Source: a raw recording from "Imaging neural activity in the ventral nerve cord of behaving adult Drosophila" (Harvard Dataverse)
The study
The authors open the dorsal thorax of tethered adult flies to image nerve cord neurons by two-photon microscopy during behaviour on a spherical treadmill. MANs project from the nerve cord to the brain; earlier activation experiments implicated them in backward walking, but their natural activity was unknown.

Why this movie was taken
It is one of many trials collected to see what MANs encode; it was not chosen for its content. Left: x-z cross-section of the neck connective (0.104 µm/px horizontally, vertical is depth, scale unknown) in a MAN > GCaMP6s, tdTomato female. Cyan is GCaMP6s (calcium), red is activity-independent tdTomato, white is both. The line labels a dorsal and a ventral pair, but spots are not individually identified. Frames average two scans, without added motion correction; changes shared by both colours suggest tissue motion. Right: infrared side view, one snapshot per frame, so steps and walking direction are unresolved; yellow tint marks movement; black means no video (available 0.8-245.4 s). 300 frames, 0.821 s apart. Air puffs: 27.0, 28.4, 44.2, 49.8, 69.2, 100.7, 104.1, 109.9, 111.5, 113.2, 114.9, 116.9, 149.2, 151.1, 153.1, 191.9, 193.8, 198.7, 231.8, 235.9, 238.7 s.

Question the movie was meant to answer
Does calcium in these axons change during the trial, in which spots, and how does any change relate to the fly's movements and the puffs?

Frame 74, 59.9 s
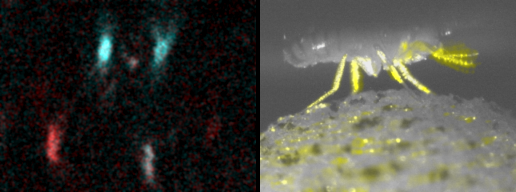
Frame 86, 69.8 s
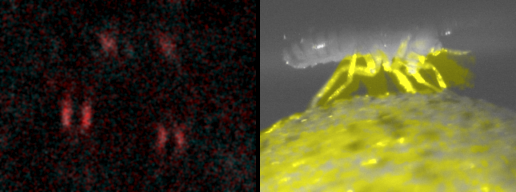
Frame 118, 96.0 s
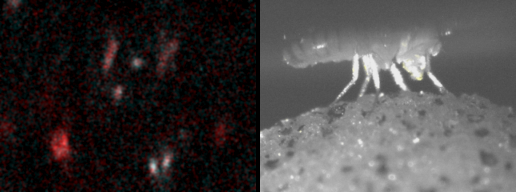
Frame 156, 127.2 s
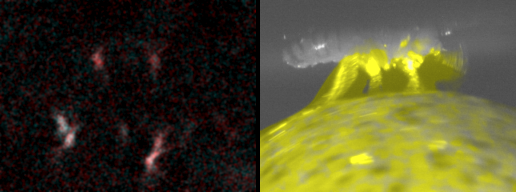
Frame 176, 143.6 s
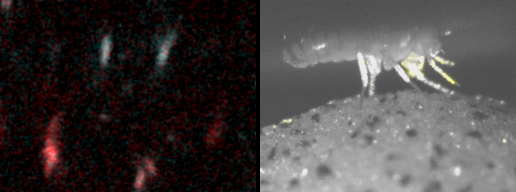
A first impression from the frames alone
Shared dorsal calcium rises precede most of the later long halts by a few seconds. Seen across the notes: the sustained halts near 60, 95-96, 143, 187 and 225.7 s each follow a shared dorsal rise (53.3 with its peak at 59.1-59.9, 91.1, 137.1, 182.2 and 218.3 s), with lags of roughly 3 to 8 s. The notes treat dorsal calcium at a halt as clearance after movement ends, but these rises begin while the ball still turns. Earlier activation work led to the proposal that MANs support backward walking partly by suppressing forward walking, so a role in ending a bout, or in reporting the action that ends it, is plausible. Counterexamples: halts near 22, 36 and 197.8 s had no dorsal rise, and rises at 70.6, 119.8, 159.2 and 201.9 s were not soon followed by a long halt. The signal is therefore neither necessary nor sufficient, and frequent rises could produce this order by chance.

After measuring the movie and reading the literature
Dorsal calcium rises do not predict stopping
Paired nerve-cord axons of a walking fly light up seconds before five of its eight stops, but about four would be expected by chance because the flashes are frequent during walking, and two other flies did not show a reliable link either.

What could not be tested comes first: ball direction and speed, the identity of each leg act, all MAN trials, and any manipulation of the cells. Nothing here concerns cause.

The sighting is accurate. The two dorsal axons brighten together (r=0.96), with green up 2.64-fold and red 1.10-fold at onset. Of eight halts, five follow a rise by 2.5-8.2 s and three do not. Four of 13 rises lead to no halt for over 20 s. Averaging two scans per frame blurs onsets by about a second and cannot produce those lags.

The order carries little information. All 13 rises begin in moving frames, so a halt can only come later, and 45% of walking frames from 53 to 226 s already have a rise 2-8.5 s behind them. Walking-time shifts give 3.9 of 8 halts preceded within 8.2 s; the fly gave 5 (p=0.31).

Two other movies could be tested. Fly1 shows no relation (4/10 halts, p=0.42). Fly2 looks convincing by eye (8/13, p=0.09), but its rises follow walking start at a steady delay (SD 1.4 s), while the interval to the end varies (SD 3.9 s) and grows with bout length (rho 0.78). Its bouts are short, so rises land near the end. Against walking frames matched for time since start, 14 of 41 rises in three flies are followed by a halt within 4.1 s, with 11.7 expected (p=0.24).

Several measurements go the other way. Looser nulls give pooled p=0.02-0.03. Dorsal ratio late in the bout is higher in main and fly2, not reliably (p=0.38, 0.07). In the main movie, rises are timed more tightly to the halt than to the start (SD 1.9 against 3.1 s, five bouts). Power is only about 60% for a link to three quarters of halts and 15-26% for half. A weak link therefore survives. The left ventral ratio also correlates with the dorsal at 0.43, though it barely changes at dorsal onsets.

What is seen is that 58 of 58 rises in four flies, one trial each, begin in moving frames. Three of the four trials beat shifts; fly3 has p=0.067. This fits the nearest paper, which ties dMAN events to six-legged pushes, and a later screen reporting pushing and backward walking. That these rises mark pushes is inference: ball blur is low at onset in all four movies, but only clearly in two, and tint disagrees.

The halting interpretation is not supported. Only a negative test in three flies, and a start-timed hint in one, goes beyond print.

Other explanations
1. Dorsal cells end bouts or announce a halt (about 6%).
For: with onsets placed at random walking frames, 14/31 pooled halts within 4.1 s against 9.3 (p=0.03), and 20/31 within 8.2 s against 14.8 (p=0.02). Fly2 has p=0.01-0.03 in whole-trace shifts and random placement, and its ball movement falls 3.3 s after onset (z=-3.3).
Against: walking-time shifts give pooled p=0.13 and 0.16, matched walking frames 0.24 and 0.29, and 3/8 main halts have no rise.

2. Fly2 rises are timed from bout start (about 75% as the account of fly2's lean).
For: in 11 halt-ending bouts the start-to-rise interval has SD 1.4 s and is nearly independent of bout length (rho 0.24, p=0.48). The rise-to-end interval has SD 3.9 s and grows with bout length (rho 0.78, p<0.01).
Against: one trial of one fly; in the main movie the end interval is the tighter one.

3. Motion or focus artefact (about 3%).
Against: red changes 1.02-1.10-fold at onset while green changes 1.78-2.86-fold.
For: the left ventral ratio correlates with the dorsal at 0.43 and the right at 0.31. At dorsal onsets they change little (0.49 to 0.56; 0.87 to 0.90), so some shared signal or motion remains possible. My earlier statement that the ventral axon does not follow was too strong.

4. Puff response (about 2%). Delays to the next onset run from 1.4 to 26 s, three puffs have none after them, and fly2 and fly3 have rises without puffs (metadata).

5. A weak real halt link is missed. Power at the 8.2 s window is 100% if every halt is preceded, about 60% for three quarters and 15-26% for half.

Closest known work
PMC6197219 (opened) is nearest: same dataset, shared dMAN events tied to push-downs. It does not test halts. What is left as new here is only a negative halt test in three flies and one fly2 timing hint.
PMC10076225 (opened): MANs show prominent encoding of pushing and backward walking, weaker of forward walking. No pre-halt MAN result in the passages read.
PMC11446846 (opened): different ascending neurons (Brake) whose activation halts walking. It does not show that MANs are such cells.
PMC7710706 and PMC6264072: seen in search only, not opened.

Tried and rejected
- Whole-trace shifts and random placement at walking frames: p=0.01-0.03 in fly2, and 0.02-0.03 pooled by placement. Rejected as too liberal, because shifts place rises in rest and placement ignores spacing.
- Threshold sweep: no p<0.05 in main, fly2 or fly1. Fly2 ranges 0.07-0.67.
- Last 3.3 s of each bout against the earlier part: main 0.52 against 0.30 (p=0.38), fly2 0.62 against 0.34 (p=0.07), fly1 0.32 against 0.42 (p=0.47). The first two lean towards the reader's claim.
- Display clipping: at most 1% of image pixels saturate in any frame. Clipping can lower peak ratios but not create onsets.
- Averaging: two scans per 0.821 s frame and sync within about one frame blur onset by roughly 1 s, less than the 2.5-8.2 s lags. Tissue motion splits spots, but red is stable at onset. The movie is a whole trial, not an excerpt. The selection came from naming five of eight halts.
- Dorsal identity in fly2 and fly1 is inferred from position and shared activity.
- Not runnable: ball direction and speed, push-down identification, all MAN trials, silencing or activating dorsal cells.

